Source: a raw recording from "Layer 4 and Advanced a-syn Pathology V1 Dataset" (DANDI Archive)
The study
Alpha-synuclein preformed fibrils, which seed Lewy-like aggregates, were injected into mouse primary visual cortex (V1). Neuronal calcium was then imaged in vivo to follow activity in layer 4 (3-6 months after injection) and, in another mouse line, at an advanced stage of pathology.

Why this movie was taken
It is one of many recordings in the collection, not chosen for its content. It shows live Scnn1a-Cre:GCaMP8s mouse 1149, 4 months after injection; the file does not say whether it received fibrils or was a control. Two-photon imaging shows GCaMP8s, mainly in layer 4 excitatory neurons; it brightens when they fire and does not label aggregates. The run is labelled DG, read as drifting gratings; stimulus times are not stored. Left: fluorescence. Right: rise above baseline (dF/F, 0 to +179%) in the same field; baseline is each pixel's 30th percentile in this clip. Fine speckle is noise; embossed edges are tissue motion. The clip is an excerpt (raw frames 697-1296 of 1500, 10 per second), 4 averaged per frame: 150 frames, 0.4 s apart, 0 to 59.6 s of clip time. Frames were rigidly aligned and smoothed; bleaching was not corrected. Scale not recorded; orientation may be rotated or mirrored.

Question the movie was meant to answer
Which labelled cells or regions change in calcium signal during the visual stimulation run, when, and are any changes shared across the field?

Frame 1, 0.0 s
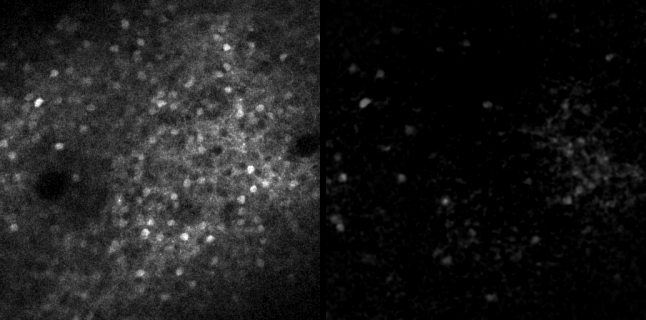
These are excitatory neurons of layer 4 in mouse primary visual cortex, the main target there of visual input relayed by the thalamus. When a neuron fires, calcium enters through voltage-gated channels and binds GCaMP8s, so its cell body brightens; the sensor also fills dendrites and axons, whose pooled signal forms the haze of neuropil between somata. The two round dark gaps are probably blood vessels, which exclude the sensor and cast shadow. Drifting gratings should recruit neurons whose receptive fields and tuning match the stimulus, and the wider study asks whether alpha-synuclein pathology alters such activity. This animal's treatment is unknown, and aggregates are not visible here.

At this moment the network is mostly near its baseline, with sparse activity. Many somata are visible in raw fluorescence, but only a scattered few stand above baseline in dF/F, the strongest in a cell that is also bright at rest. Static brightness alone may reflect sensor expression rather than firing. Beside the smaller dark gap, a patch of neuropil with several embedded somata is weakly elevated together, which suggests local shared input or the tail of an earlier response. Its mesh-like texture fits fine processes, although noise contributes. A single frame cannot show whether this patch is rising or decaying, or whether a grating is present.

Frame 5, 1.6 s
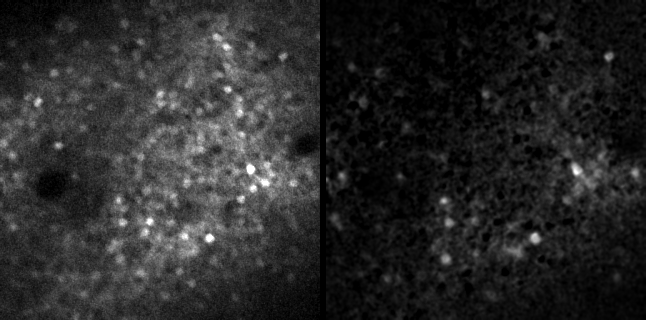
A few layer 4 neurons fire in sustained fashion while a broader, weaker signal appears at the end. The neuron near the smaller vessel climbs from 0.4 s onward, and another in the lower cluster strengthens over the same second. Such stepwise build-up suggests continued spiking, with calcium entering faster than it is cleared. These cells may share a preferred stimulus, but no stimulus times can confirm it. The upper part of the neuropil patch fades as these somata rise, so that part was probably the tail of earlier activity, while signal persists around the active neuron.

Between 1.2 and 1.6 s, neuropil lifts slightly across much of the field, leaving many soma-sized spots dark. This could be shared input to dendrites and axons without firing in those cells. However, the raw view also softens and shifts, and the bright neuron far from this cluster dims, so brain movement out of the focal plane probably contributes. Animal movement could cause both.

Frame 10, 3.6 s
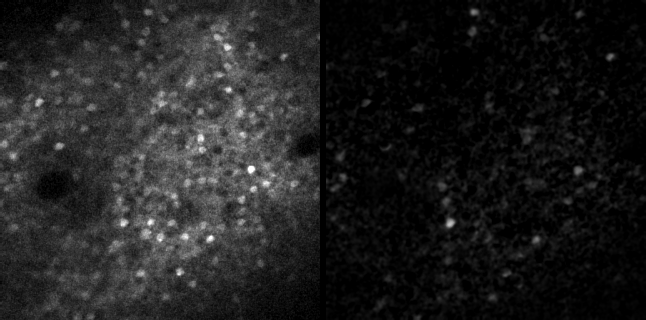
Layer 4's few active somata wind down, while the field-wide neuropil signal falls, returns in full and falls again. The neuron near the smaller vessel dims steadily from its 1.6 s peak to less than half by 3.6 s, and the neuropil around it fades too. This fits falling spike rates as calcium is pumped out and unbinds GCaMP8s. The lower-cluster neuron drops at 2.0 s, recovers a little and fades after 2.8 s, while a neuron farther along the cluster peaks at 2.0 s, dips and is bright again at 3.6 s. Different timing argues against a single drive setting the firing of every cell.

The neuropil halves by 2.0 s, is as high again at 2.8 s as it was at 1.6 s, and is mostly gone by 3.6 s. At the second peak the somata are sharper than before, and quiet ones keep their full contrast against their surroundings, so defocus is unlikely to create it. A brief shared input to dendrites and axons is more plausible, although nothing ties it to a grating.

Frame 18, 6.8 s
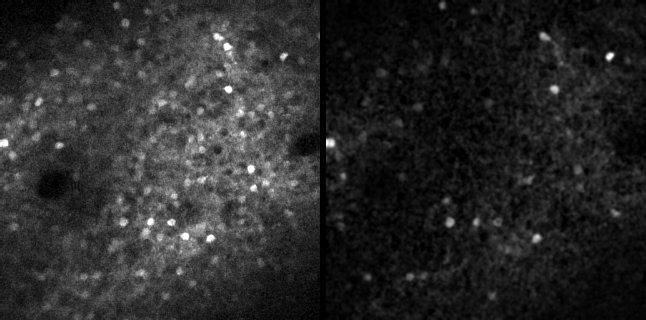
After about two quiet seconds, layer 4 enters a new, broader episode of activity that recruits neurons at different times. Neuropil stays near baseline until 5.6 s while a few somata fire on their own: a neuron at the field edge beyond the larger vessel is active by 4.8 s and stays high, and in the lower cluster one neuron carries on from before as a neighbour joins it.

At 6.4–6.8 s several neurons on the smaller vessel's side of the field brighten together, one with a thin process trailing from it, probably a dendrite sharing its calcium rise. Neuropil lifts around them and more weakly across the field, most strongly on that side. Quiet somata stay distinct from their surroundings at the peak, so a change of focus explains little of it. This overlap fits shared input to the local dendrites and axons, perhaps from a grating onset or a change in arousal. The brightest responders had begun to climb by 6.0–6.4 s, so their spiking builds with the neuropil rather than following it.

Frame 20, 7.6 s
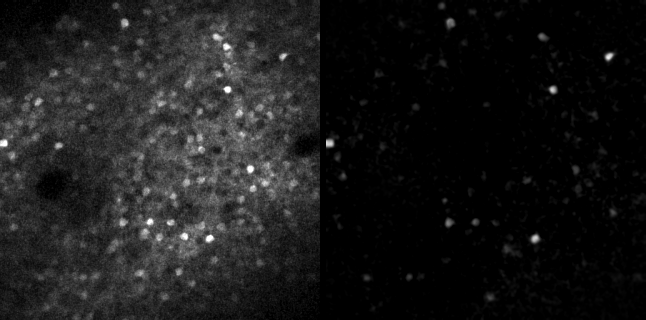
The broad part of the episode ends, while a small set of layer 4 neurons stays active. Neuropil halves by 7.2 s, loses its lift first on the larger vessel's side, keeps a faint remnant near the smaller vessel, and is near baseline by 7.6 s. Yet the edge neuron beyond the larger vessel, two bright responders on the smaller vessel's side and one lower-cluster neuron all remain high. The lower-cluster neuron even strengthens at 7.2 s. Their persistence through the loss of neuropil signal supports continuing spiking, although slow calcium clearance could hold up some of it.

Another neuron, far from these, jumps at 7.2 s and holds at 7.6 s in both views, so recruitment continues as the neuropil falls. The dendrite-like process fades while its soma dims. The shared input was therefore probably brief, lasting about a second, whereas individual cells kept firing beyond it.

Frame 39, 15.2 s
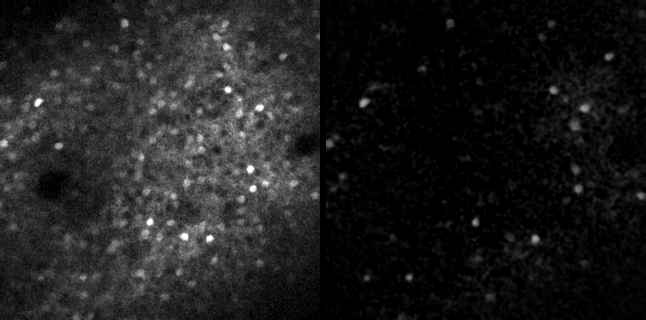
Layer 4 passes activity from one set of neurons to another in two bouts, separated by a quiet second or more. In the first, neuropil rises broadly from 8.4 to 10.4 s while the edge neuron beyond the larger vessel, a bright responder on the smaller vessel's side and the lower-cluster neuron stay strong. Another neuron on the smaller vessel's side joins them by 9.6 s. Neuropil then returns to baseline at 11.2–12.0 s, and the somata dim with it without all going silent.

In the second bout, from 12.8 s, the newly joined neuron fires again and more strongly, peaking at 13.2 s and declining to 15.2 s. Several neighbours brighten with it, and a neuron across the field is bright by 13.6 s. Neuropil now rises mainly around this group rather than evenly, which fits local input and activity in nearby fine processes. The tissue view is steady throughout. A change in grating could produce this turnover by favouring differently tuned cells, but so could spontaneous activity or a change in arousal.

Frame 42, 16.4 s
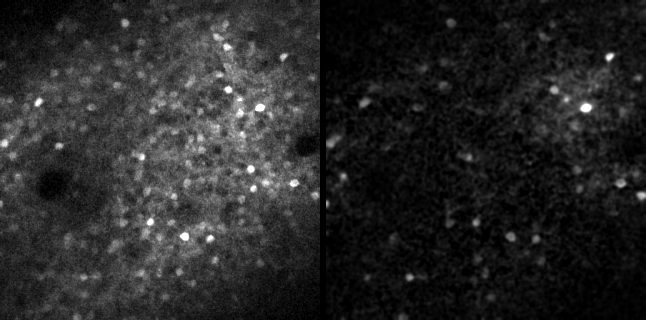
A local group of layer 4 neurons on the smaller vessel's side now responds strongly, while other cells fall away. One neuron jumps within 0.4 s and stays very bright through 16.4 s, in raw fluorescence too, as expected of a burst followed by continued spiking. A neighbour nearer the field edge also brightens by 15.6 s, and a small spot between active somata strengthens, perhaps a process or an out-of-plane cell. Beyond the vessel, another neuron emerges at 16.0 s and is brighter by 16.4 s.

Neuropil around the brightest neuron rises with it and persists, even when the weaker field-wide haze drops at 16.0 s. That locality favours shared input and activity in nearby dendrites and axons over a focus shift, although out-of-focus light from the bright soma may add a little. Nearby somata and the active neuron across the field dim meanwhile, so the response is selective. A grating change could cause this, but no stimulus time confirms it.

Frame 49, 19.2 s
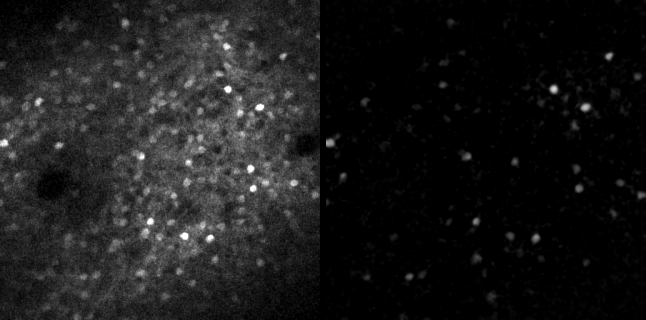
The local layer 4 episode runs on with its neurons firing on different schedules, then stops across the field. As the brightest neuron begins a slow decline, its neighbour jumps within 0.4 s at 16.8 s and stays bright to 18.8 s, consistent with a burst followed by continued spiking. The neuropil around them falls by about half by 17.2 s while both somata remain bright, so light from these cells cannot explain much of it; shared input to local processes is more plausible. The small spot between them also fades early, so it is probably a separate process or cell.

Recruitment shifts elsewhere: the neuron beyond the smaller vessel peaks at 16.4–16.8 s and then weakens, another below the vessel strengthens by 17.6 s, and a mid-field neuron emerges by 18.4 s. Neuropil lifts once more across the field at 18.0–18.4 s, then falls to baseline by 19.2 s as many somata dim. Tissue structure is unchanged, so this joint fall is probably a real end to shared activity. No grating change can be assigned.

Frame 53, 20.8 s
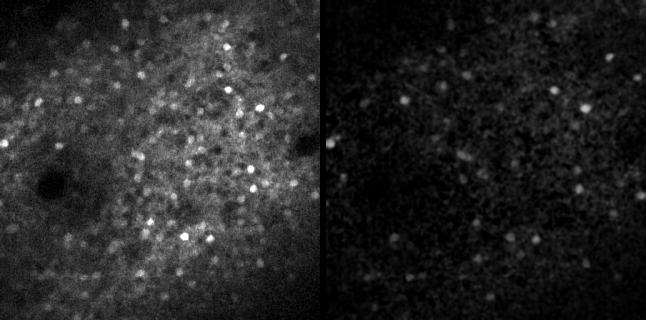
Layer 4 finishes its decay and then enters another shared rise. From 19.2 to 20.0 s the active neurons mostly weaken while neuropil sits at baseline, as expected when spiking slows and calcium is cleared. Neuropil then lifts at 20.4 s, first on the side away from the lower cluster, and by 20.8 s across most of the field. A neuron on the larger vessel's side, at baseline at 20.0 s, is high by 20.4 s and brighter at 20.8 s in raw fluorescence too, so it is the clearest new responder. Of the two strong neurons on the smaller vessel's side, one levels off while the one nearer the vessel is brighter again, perhaps from renewed firing.

Quiet somata stay sharp and become slightly brighter rather than dimmer during this rise, as expected if active neuropil surrounds them and not if they slip out of focus. Shared input or a change in arousal is therefore the likelier cause; a grating onset remains unproven.

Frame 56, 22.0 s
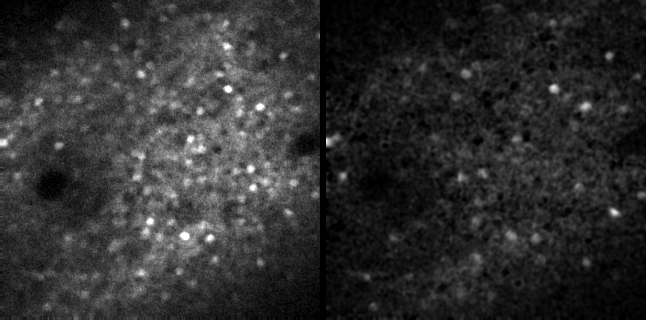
Layer 4 recruits more neurons as the shared neuropil rise reaches its peak. A mid-field neuron jumps within 0.4 s at 21.2 s, while the raw view is still sharp, then eases only partly and stays raised to 22.0 s, so some spiking probably continues. A neuron below the smaller vessel, near the field edge, jumps at the same time and grows brighter through 21.6–22.0 s. A lower-cluster pair also strengthens at 21.2 s and then softens. The responder on the larger vessel's side declines gradually to about half its peak, fitting slowed firing.

Most of the neuropil rise is already present by 21.2 s, before the view changes. At 21.6 s somata blur slightly and soma-sized dark spots appear, so the brain probably moves a little. Yet quiet somata do not lose brightness, and the lift is strongest in a diagonal band of the field rather than uniform. Shared input or arousal therefore probably explains most of the rise, with movement adding detail to its texture.

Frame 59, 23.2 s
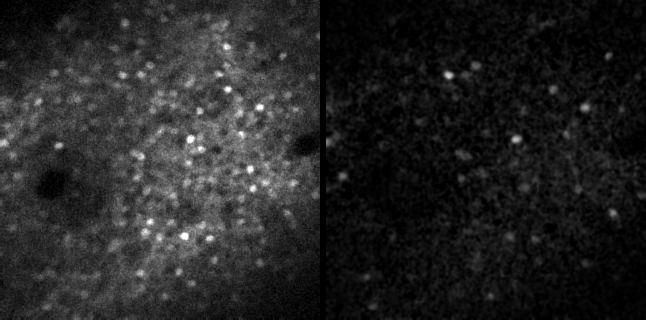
Layer 4 returns to sparse firing, with two neurons building up as the shared neuropil signal clears. The mid-field neuron that jumped at 21.2 s grows steadily brighter again from 22.0 to 23.2 s. Another, on the side of the field away from the lower cluster, emerges at 22.8 s and is strong by 23.2 s in both views. This stepwise rise suggests continued spiking. Both stand out while most somata sit near baseline, although moving edges beside the mid-field cell make its exact time course less certain. A close neighbour of the second neuron is already active at 22.4 s, but the two do not rise in step.

Other responders decay: the neuron below the smaller vessel dims gradually, as does one on that vessel's side, and the lower-cluster pair is nearly gone, fitting slowed spiking and calcium clearance. Neuropil stays raised to 22.8 s and halves by 23.2 s. Somata are no sharper afterwards than before, so the fall is better read as shared activity ending than as the tissue coming back into focus.

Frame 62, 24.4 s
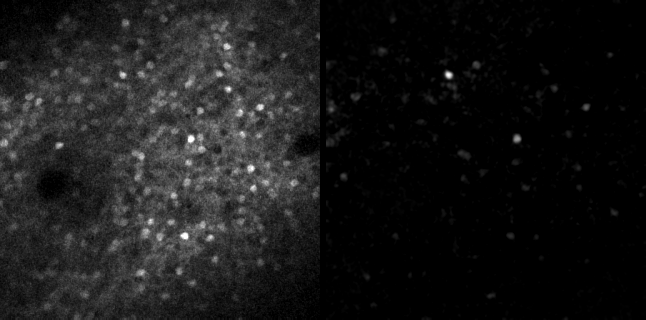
Layer 4 settles into very sparse firing, with two neurons staying active as the surrounding network quiets. The neuron on the side away from the lower cluster strengthens through 24.4 s, so it is probably still spiking; faint spots beside it may be its processes or nearby neuropil. The mid-field neuron stays bright and loses its smeared edge by 23.6 s, which makes its activity more secure. It weakens by about a fifth by 24.4 s.

The neuron below the smaller vessel, the one on that vessel's side and the lower-cluster pair all fade gradually, fitting slowed spiking and calcium clearance. Neuropil falls to baseline by 24.0 s while somata remain recognisable in the raw view, so the last of the shared signal was probably real calcium being cleared. A few faint somata persist on the larger vessel's side, too slight to call a new response.

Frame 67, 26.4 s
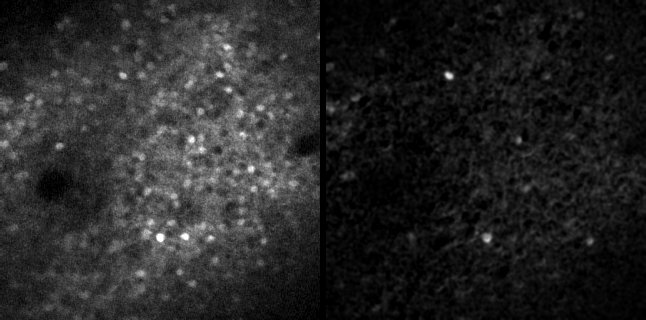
Layer 4 passes through a very quiet second, then new neurons become active as another field-wide rise begins. In the lower cluster, one neuron appears weakly by 25.6 s and jumps at 26.4 s in both views, as expected when a few spikes give way to a burst. Its neighbour is almost as bright in raw fluorescence but near baseline in dF/F, so that brightness is standing signal rather than a new response. Another neuron on the smaller vessel's side, toward the field edge, builds from 25.6 to 26.4 s.

The neuron away from the lower cluster remains strong throughout, probably through continued spiking, while the mid-field neuron decays gradually. Neuropil lifts faintly at 26.0 s and widely by 26.4 s, somewhat more on the smaller vessel's side. Both new neurons began earlier, as building shared input or arousal would predict. Soma-sized dark spots and a slight change in the view at 26.4 s show some brain movement, but quiet somata brighten rather than dim, so most of the rise is probably real neuropil activity. A grating onset remains unproven.

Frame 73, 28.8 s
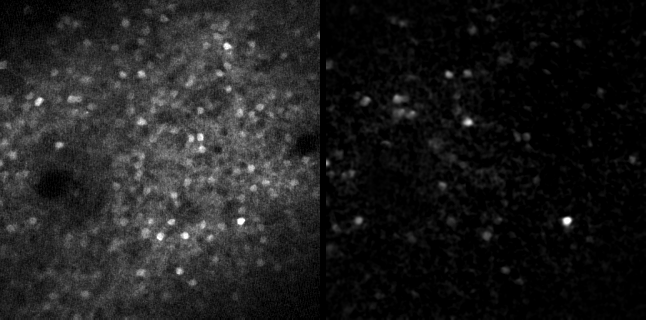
Layer 4 recruits a new set of neurons as the shared neuropil signal clears, and activity extends to the larger vessel's side. Neuropil peaks at 26.8 s, falls from 27.2 s and is near baseline across the smaller vessel's side by 28.0 s. Small brain movement accompanies the peak, but quiet somata keep their brightness, so shared activity probably makes up most of it. A neuron beyond the lower cluster, on the smaller vessel's side, rises from 26.0 s, jumps at 26.8 s and again at 27.6 s as the neuropil drops, and stays very bright in both views, so it is probably still spiking.

Near the larger vessel, several neighbouring neurons build from 26.8–27.2 s and persist from 28.0 s, while a cell between them and mid-field strengthens steadily to 28.8 s. Such clustered timing could reflect shared input, perhaps a grating or arousal change, with a weak neuropil lift lingering mainly on that side. The lower-cluster neuron decays meanwhile, and the one toward the field edge fades from 26.4 s, suggesting a brief response.

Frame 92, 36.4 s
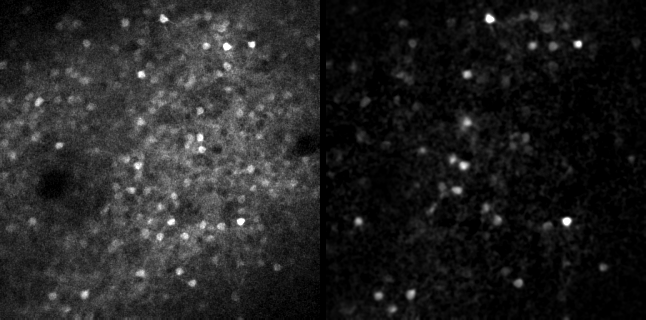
Layer 4 falls to a lull, then a widely scattered set of neurons switches on nearly together. After a modest neuropil rise at 30.4–30.8 s, activity is lowest at 31.6–32.4 s. The group near the larger vessel fades gradually, while the neuron beyond the lower cluster stays very bright for the whole interval. That far outlasts GCaMP8s decay, so the cell almost certainly keeps spiking.

At 32.8–33.2 s about a dozen neurons begin within two frames as neuropil steps up. One at the field edge away from the lower cluster lights up with thin processes, probably dendrites, and several nearby cells follow at once. A mid-field neuron and some near the opposite edge join later, by 34.8–35.2 s. Of two adjacent somata, one strengthens as the other fades.

The tissue view is steady, so focus explains little here. The joint onset points to shared input; mouse V1 neurons with different tuning are known to intermingle, so a new grating could recruit such a scatter, but spontaneous activity or arousal remain possible.

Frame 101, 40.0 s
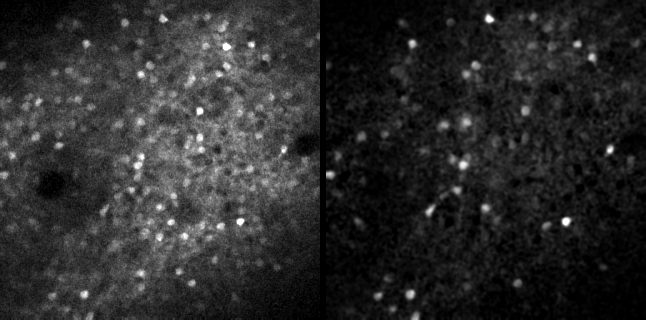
Layer 4 keeps a core of neurons active while the rest of its active set turns over gradually. The neuron beyond the lower cluster and the edge neuron with the thin processes stay bright throughout, probably through continued spiking. By 38.0 s a mid-field neuron has appeared; it peaks at 38.8 s and then falls to about two-thirds, fitting a burst with some continued firing. A cell beside the smaller vessel emerges at the same time but strengthens to 40.0 s. Others join later, including several on the larger vessel's side, while some earlier responders dim.

In mid-field, a soma peaks near 37.6 s and weakens as an elongated structure, joined to it by a fine strand, brightens. It could be a dendrite with its own calcium rise, but the opposite timing equally fits a separate cell.

Neuropil climbs steadily to 38.8 s, at least doubling, dips at 39.6 s and returns at 40.0 s. Somata keep their contrast as it does so, which suggests growing shared input rather than a focus shift. A grating, arousal or spontaneous activity could each supply it.

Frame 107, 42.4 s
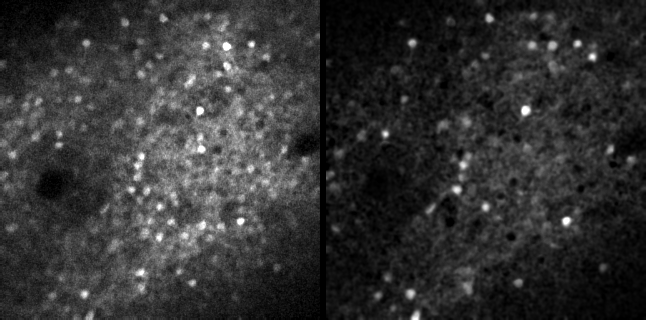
Layer 4 eases back only partly, then one neuron fires again strongly with the largest shared neuropil rise so far. Neuropil falls by about two-fifths from 40.0 to 41.2 s but stays well above its quiet level, and several somata remain bright. A neuron on the smaller vessel's side, away from the lower cluster, appears at 40.4 s, peaks at 40.8–41.2 s and weakens, fitting a short burst. A cell on the larger vessel's side also appears and persists.

The mid-field neuron that peaked at 38.8 s, still moderately active, jumps at 42.0 s in both views and stays bright, as expected of a second burst followed by continued spiking. Neuropil rises with it, most in a diagonal band through mid-field. Somata keep their contrast at 42.0–42.4 s, so shared input or arousal explains this better than a focus shift.

The cell beside the smaller vessel dims early. The soma linked by the strand now strengthens as the elongated structure fades; the strand itself is visible at 42.4 s, so the two could be one neuron with differing calcium or separate cells.

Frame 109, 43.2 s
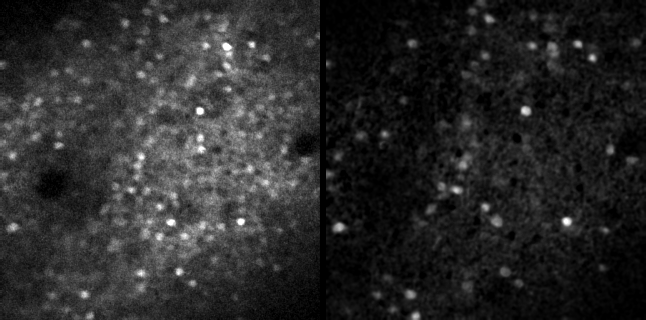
Layer 4 loses part of its shared lift while a few neurons begin new responses. Neuropil falls by about two-fifths from 42.4 to 43.2 s but is still clearly raised across the field. The mid-field neuron that burst at 42.0 s dims only slightly, and the one beyond the lower cluster stays bright, so both are probably still spiking; slow calcium clearance may hold up part of the first cell's signal.

A neuron at the field edge beyond the larger vessel appears weakly at 42.8 s and is strong by 43.2 s. A lower-cluster neuron also builds in both views, and another farther along brightens by 43.2 s. Their rise against falling neuropil favours new spiking.

Many other responders dim together, including one beside the larger vessel. Slowed firing could explain this, but focus also moves at 42.8 s: somata blur slightly, the strand disappears, its soma changes shape, and another soma-like spot appears nearby. Part of the joint dimming, and the loss of the strand, may therefore come from a small change of plane. No grating change can be assigned.

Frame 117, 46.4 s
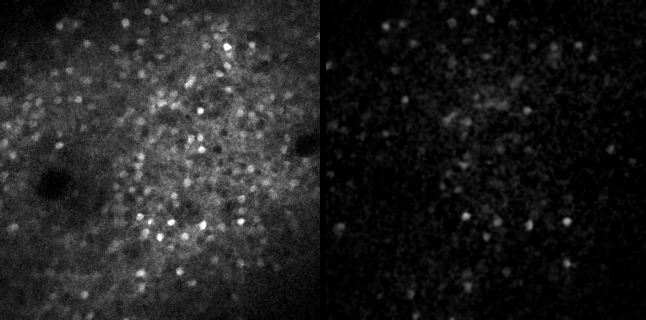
Layer 4 runs down over several seconds while a few neurons in and near the lower cluster start new responses. The cell beyond the lower cluster and the mid-field neuron that burst at 42.0 s both dim to 46.4 s, and the edge neuron beyond the larger vessel decays from a peak at 43.6 s, fastest at first. Gradual decay over seconds suggests that spiking tapers off, because GCaMP8s should clear faster after an abrupt stop.

Neuropil declines with them, to less than half its 43.2 s level by 46.4 s, but has not yet reached its quiet level. Somata are sharp by then, so much of this fall is probably real. Between 43.6 and 44.4 s, however, several somata vanish, others appear, and an elongated structure emerges near the mid-field neuron. That simultaneous exchange looks partly like a small focus shift.

Against this decline, a lower-cluster neuron rises from 45.6 s and is prominent by 46.4 s, joined by another farther along and one beyond the cluster. These local onsets favour new spiking, but do not establish a grating change.

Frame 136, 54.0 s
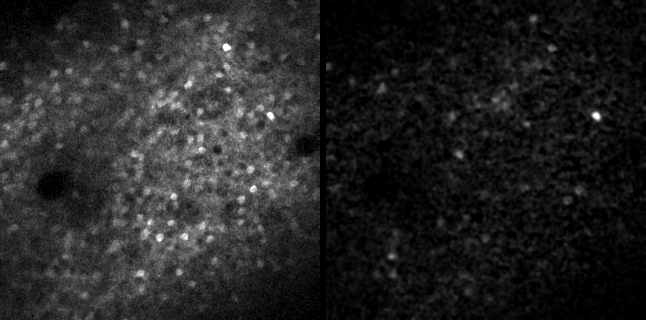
Layer 4 falls almost silent, is stirred by one brief shared pulse, and then switches on again abruptly. The restart seen at 46.4 s did not develop: by 47.6 s its neurons are dimmer and neuropil is at baseline. The resting somata look as they did in earlier quiet spells, so low spiking explains this better than lost focus. At 49.6–50.8 s neuropil lifts weakly across the field, peaking at 50.0 s, and the neuron that is bright even at rest rises with it; by 51.2 s the neuropil is quiet again.

At 52.4 s neuropil steps up within 0.4 s, and in the same frame a neuron near the smaller vessel jumps in both views; it is still very bright at 54.0 s. This fits a burst followed by continued spiking, together with shared input or a change in arousal. Quiet somata keep their contrast, so a focus shift is not needed. A few scattered somata, including a pair below that vessel, are visible by 54.0 s.

A patch of upper mid-field neuropil rises with each shared event and falls back between them, so it probably reflects local activity.

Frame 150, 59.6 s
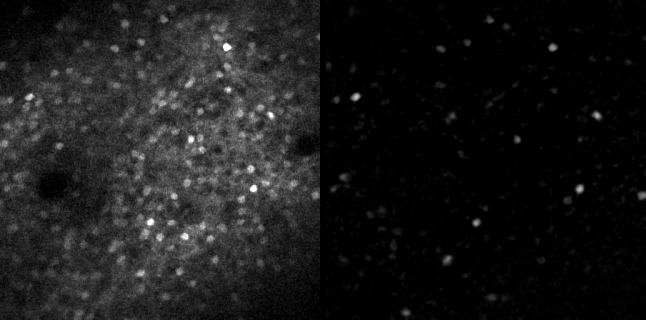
Layer 4 builds its broadest scattered response since the silent spell in two coordinated steps, then winds down while the somata outlast the neuropil. The neuron near the smaller vessel stays very bright to 57.6 s, so it probably keeps spiking. In the first step, at 54.8–55.6 s, a cell beyond the larger vessel jumps, a mid-field neuron joins it, and about a dozen onsets fall within three frames. In the second, at 57.2 s, one of the pair below the smaller vessel surges while its partner stays weak, a nearby edge neuron lights up, and a lower-cluster neuron and the cell that is bright at rest strengthen. The recruitment is selective but shares its timing; a grating or arousal change could cause it, but neither is proven.

Neuropil, moderate until 56.4 s, peaks across the field with the second step, weakens by 58.8 s and is near its quiet level by 59.6 s, as active somata dim. Somata remain sharp, so reduced shared activity explains this better than defocus, and the drop is too fast for bleaching. The upper mid-field patch again brightens and fades with the field.

